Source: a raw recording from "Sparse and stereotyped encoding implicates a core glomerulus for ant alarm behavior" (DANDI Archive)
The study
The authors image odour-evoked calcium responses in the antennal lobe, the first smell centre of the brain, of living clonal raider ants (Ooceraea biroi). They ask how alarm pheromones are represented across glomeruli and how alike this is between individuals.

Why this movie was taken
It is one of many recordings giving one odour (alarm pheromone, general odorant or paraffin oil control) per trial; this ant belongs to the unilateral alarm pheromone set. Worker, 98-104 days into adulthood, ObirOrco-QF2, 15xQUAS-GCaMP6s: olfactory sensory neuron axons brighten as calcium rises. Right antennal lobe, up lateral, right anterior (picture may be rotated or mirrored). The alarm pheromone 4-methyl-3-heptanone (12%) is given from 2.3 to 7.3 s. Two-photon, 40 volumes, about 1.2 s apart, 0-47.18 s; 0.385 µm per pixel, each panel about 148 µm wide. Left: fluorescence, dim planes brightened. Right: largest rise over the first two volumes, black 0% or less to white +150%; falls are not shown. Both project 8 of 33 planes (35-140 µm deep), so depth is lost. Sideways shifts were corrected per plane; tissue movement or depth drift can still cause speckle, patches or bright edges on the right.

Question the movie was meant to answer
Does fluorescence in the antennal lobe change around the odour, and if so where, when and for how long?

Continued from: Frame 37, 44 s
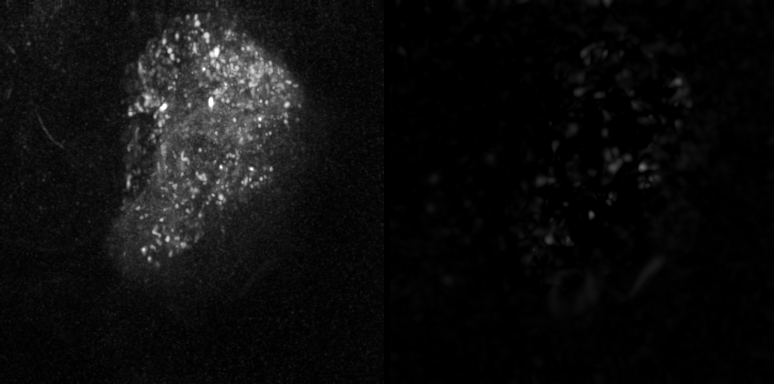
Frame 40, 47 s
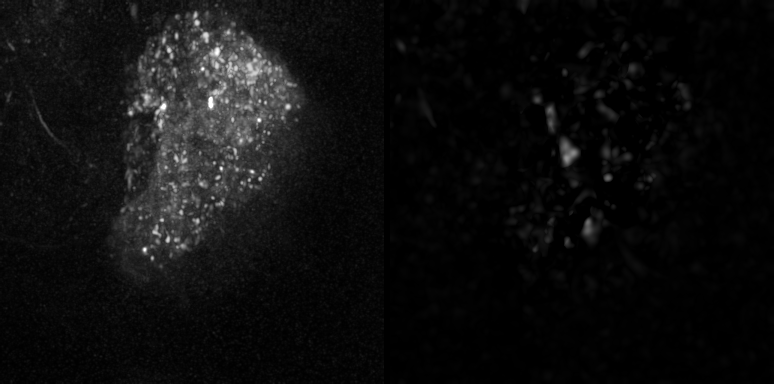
The brain has probably shifted once more at about 45 s, 38 s after the odour's scheduled end, bringing displacement rises back rather than starting a new sensory response. The triangular patch near the fibre side, about 7 by 10 µm, and the elongated rise above it reappear in one volume at 45 s, as the lobe's puncta move away from their resting pattern, then hold to 47 s. Meanwhile the ring and rod beyond the lower end fade, and by 46 s the curved fibre outside lengthens and shows a rise itself, which calcium in glomerular terminals would not explain.

A patch about 5 by 7 µm grows toward the lower end, only a small spot at 46 s and clear by 47 s. It lies about 14 µm from the original responding site, which is itself back near baseline, so it does not show renewed firing there. The lower-middle core is also near baseline, with only weak spots around it.

Overall, the two sites that held from about 8 to 27 s remain the best candidates for sparse, lasting pheromone input. The lower-end site still stood out at 33 s, when the brain was nearly back in place, and both had faded almost completely by 44 s. Their exact duration cannot be separated from movement.

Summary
Olfactory sensory neurons carry odour-driven spikes from the antenna to terminals in antennal lobe glomeruli, where calcium entry drives transmitter release. GCaMP6s in these Orco-positive axons therefore reports lobe input. At 0 s the axons showed only resting fluorescence. Movement began near odour onset (odour 2.3-7.3 s), so the brief foci at 2 and 5 s are unsafe. Two small areas, in the lower-middle lobe and at the lower end, rose in steps from about 5-7 s, stood out by 8 s and were strong at 10-18 s. They waned slowly, to roughly 60% of their 13 s level by 27 s, and dropped at 28 s as the brain shifted. When the brain came nearly back at 33 s, the lower end had recovered and the lower-middle core only partly; by 44 s both were almost gone. Rises spread widely at 30 and 38 s and shrank as the tissue returned. The patch near the fibre side grew whenever the lobe left its resting depth. Displaced axons probably explain both. The resting ring-like cluster is not recognisable at 47 s, so the tissue has not fully returned.

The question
Yes, fluorescence changes around the odour, probably in only two areas, one or a few glomeruli each. Onset is about 5-8 s. The rise lasts to at least 27 s, some 20 s past scheduled offset, and probably to about 33 s at the lower end. In another trial of this ant with the same odour, the same two areas, within about 2 µm, rose from about 8 s and were strong at 12-13 s, so the response is repeatable, although the lower end there fell to about half within some 5 s. Such sparseness fits two-month-old workers of this species, in which 4-methyl-3-heptanone at 48% activated a median of two regions (PMC11265976). Movement still limits exact onset and duration, the baseline is two volumes, and no paraffin oil trial was compared.

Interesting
1. Both inputs peak after scheduled odour offset and outlast it by many seconds. GCaMP6s can decay in about 0.7 s after a spike (mouse sensory neurons, PMC5898788), so indicator lag alone is unlikely; lingering odour, continued firing or altered presynaptic inhibition could explain it, and a depth offset could contribute. In another ant, one clear response to this odour also peaked after offset, at about 10 s, but halved in about 6 s. My confidence that calcium outlasts the odour is moderate, and low on the cause. Measuring odour at the antenna and recording antennal spikes would separate these.

2. The lower-middle patch wanes unevenly: its broader lower part is clearly weaker relative to its compact upper part from 19 s, apart from a brief flare of the whole area at 23 s. A similar trend appears in the same ant's other trial. Neighbouring glomeruli, or axon groups within one, might differ in kinetics. My confidence is low to moderate, because depth also changed. Tracing glomerular boundaries in single planes and comparing time courses would test it.

3. The resting ring-like cluster suggests that sensory terminals form a shell around a sparsely innervated core, as described in honeybee glomeruli. It recurs in other trials of this ant, and in another ant the odour-evoked rise itself forms a ring about 10-12 µm wide. This could separate sensory input from other synapses. My confidence is high that the ring is real and low to moderate on its meaning. Co-labelling sensory axons, synapses and projection neuron dendrites in fixed brains would test it.

